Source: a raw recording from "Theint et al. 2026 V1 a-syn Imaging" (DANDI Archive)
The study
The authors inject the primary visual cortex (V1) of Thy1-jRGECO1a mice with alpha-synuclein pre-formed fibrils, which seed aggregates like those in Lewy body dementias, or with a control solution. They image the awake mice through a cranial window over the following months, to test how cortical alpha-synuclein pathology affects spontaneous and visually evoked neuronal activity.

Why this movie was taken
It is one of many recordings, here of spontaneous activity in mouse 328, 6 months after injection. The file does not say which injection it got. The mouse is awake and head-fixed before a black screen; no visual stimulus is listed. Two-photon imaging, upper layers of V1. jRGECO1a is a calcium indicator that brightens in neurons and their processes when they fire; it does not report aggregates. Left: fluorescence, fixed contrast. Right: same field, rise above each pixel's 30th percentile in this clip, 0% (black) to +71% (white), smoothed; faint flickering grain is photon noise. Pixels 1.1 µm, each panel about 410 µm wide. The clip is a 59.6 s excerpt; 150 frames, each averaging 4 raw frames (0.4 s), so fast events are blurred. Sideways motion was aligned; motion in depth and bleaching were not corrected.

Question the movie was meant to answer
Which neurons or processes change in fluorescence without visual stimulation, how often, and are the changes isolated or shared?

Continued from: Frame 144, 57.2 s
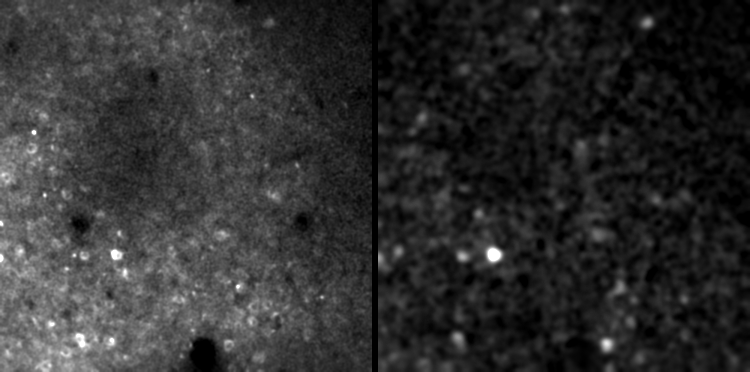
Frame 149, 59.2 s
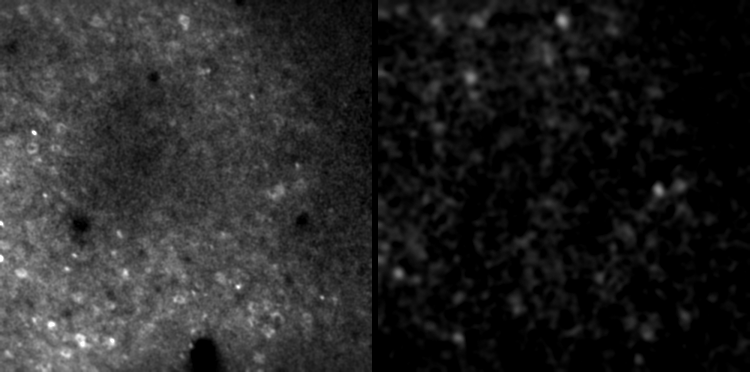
Two neighbouring neurons below and right of the left-hand vessel are active in overlapping, offset bursts before the tissue shifts in depth. The right-hand cell stays at its peak through 57.6 s, then dims steadily to 58.4 s, slowly enough to imply continued spikes and to support the burst I proposed. Its left neighbour peaks at 57.6 s and is much lower by 58.0 s as the neuropil falls. A short burst can end this fast, although the plane begins to drift from about 57.6 s and may contribute.

Two ring-shaped somata right of the large dark gap then peak in turn, at 58.0 and 58.4 s. The second is the cell that flared at 43.2, 50.8 and 53.2 s; the first is a third neighbour, below and right of it, which was not its partner at 43.2 or 53.2 s. This neuron's company changes from event to event.

By 58.8 s the first two cells are lost from the resting image. The left-margin soma that flares then and fades by 59.2-59.6 s is the one that burst from 33.6 to 35.6 s, so firing is plausible. At 59.2 s the neuropil falls while upper-field somata and the group above the right-hand vessel rise. That group also appeared at 40.0-40.8 s in a similar displaced plane, so depth movement is likelier than shared firing.

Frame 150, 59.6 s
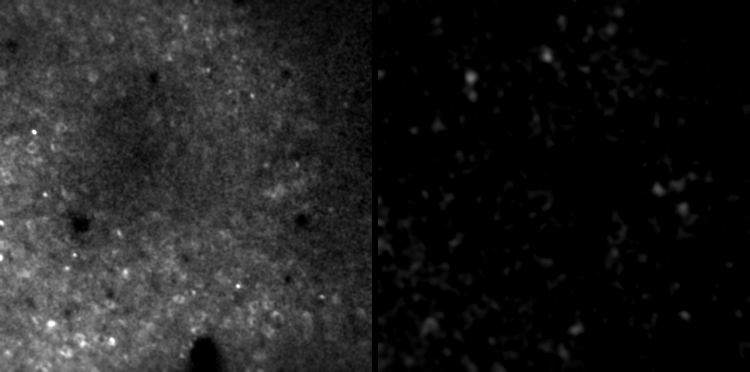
The tissue stays out of its usual plane as the clip ends, so little of this last change can be read as firing. The neuropil drops to or below baseline across most of the field within 0.4 s. The soma near the top edge, bright at 59.2 s, and two raised cells in the lower left almost vanish; a fast indicator could do this after spiking stops, and so could loss of focus. The ring-shaped cells right of the large dark gap also blur in the resting image. A spot brightens at that gap's upper edge, where a small shift of the vessel could produce it.

Against this fall, an upper-left soma keeps most of its signal, its lower neighbour stands out more as the background falls, and another soma up and to their right brightens. Beside the right-hand vessel, one cell dims while another just below and right of it rises. Firing is possible in these cells, but a change of plane could explain them equally well.

Across the minute, the best-supported activity is therefore sparse, repeated firing in individual neurons, with a few brief rises shared by many cells whose size is uncertain.

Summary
In upper-layer V1, spikes admit calcium, which binds jRGECO1a. In Thy1-jRGECO1a mice the half-decay is only about 0.11-0.18 s under light anaesthesia [PMC6181368], so each flash reports spiking within about one frame; here a typical strong somatic flash keeps about 40% of its peak 0.4 s later. Recurrent input, thalamic drive and arousal can sustain firing in darkness. Activity was mostly sparse, passing between individual neurons and small groups. A low-left soma fired in about nine bouts between 0.4 and 30 s, including steady activity at 12.0-13.2 s. Its neighbour flared alone at 17.2 s. A left-margin neuron stayed bright from 41.2 to 42.0 s, then dimmed and brightened again. Other cells burst at 15.2, 33.6-35.6, 50.8, 54.8 and 57.2 s. Many cells and the neuropil rose together near 7.2, 12.0, 30.8 and 41.2-41.6 s. The resting anatomy was displaced at 26.4, 30.8-31.6, from 40.0 to about 44 and at 58.8-59.6 s, so depth movement contributes to the rises at 30.8 and 41.2 s. At 7.6 s the anatomy was stable, so the fast end of the 7.2 s episode fits neurons falling silent together.

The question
Partly. Individual somata change without a visual stimulus, and most credible events are isolated or limited to a few cells. The best evidence is strong events in stable anatomy while neighbours stay low: 0.4-1.6, 15.2, 20.0, 27.2-28.0, 54.8-56.0 and 57.2 s. Usually about eight somata were detectably raised at once, only a few of them strongly. Bouts per cell ranged from one to about nine in the minute, but spike rates cannot be given, because averaging blurs bursts and depth shifts add and remove cells. Sharing is modestly supported: about twenty cells at 7.2 s is slightly more than independent firing would give, and in stable frames the neuropil rises when more somata are active, though some shared signal may leak between them. Sharing at 30.8 and 41.2 s is unproven because the plane moved. Small-group sharing (43.2, 46.0, 53.2 s) is plausible. Neurite-like streaks at 41.2 s may be refocused tissue. With the injection unknown, nothing here can be attributed to alpha-synuclein.

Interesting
1. One ring-shaped soma right of the large dark gap fires at 43.2, 50.8, 53.2 and 58.4 s, with a different neighbour at or just before three of these: one above right at 43.2 s, one to its left at 53.2 s, one below right at 58.0 s. It may share inputs with several cells without belonging to a fixed pair. Cell identity is well supported; shared input is a guess. Faster, depth-corrected imaging with shuffled event times, then paired recordings, would test it.

2. The two neighbours between the left vessel and the gap overlap from 41.2 to 44.0 s, then peak separately at 44.8, 50.0 and 52.4 s. Their traces show no more alternation than time-shifted ones do. Separable activity is moderately certain; inhibition between them is a guess. Longer recordings, then interneuron silencing, would help.

3. Several tiny bright points, such as one near the upper left margin, persist from 0.0 to 59.6 s while nearby somata and the neuropil change. They may be indicator held in lysosomes, known for jRGECO1a [PMC4846379], or autofluorescent lipofuscin. Persistence is clear; identity is a guess. LAMP1 staining and spectral imaging would separate these, and comparing injection groups could show whether seeding changes their number.

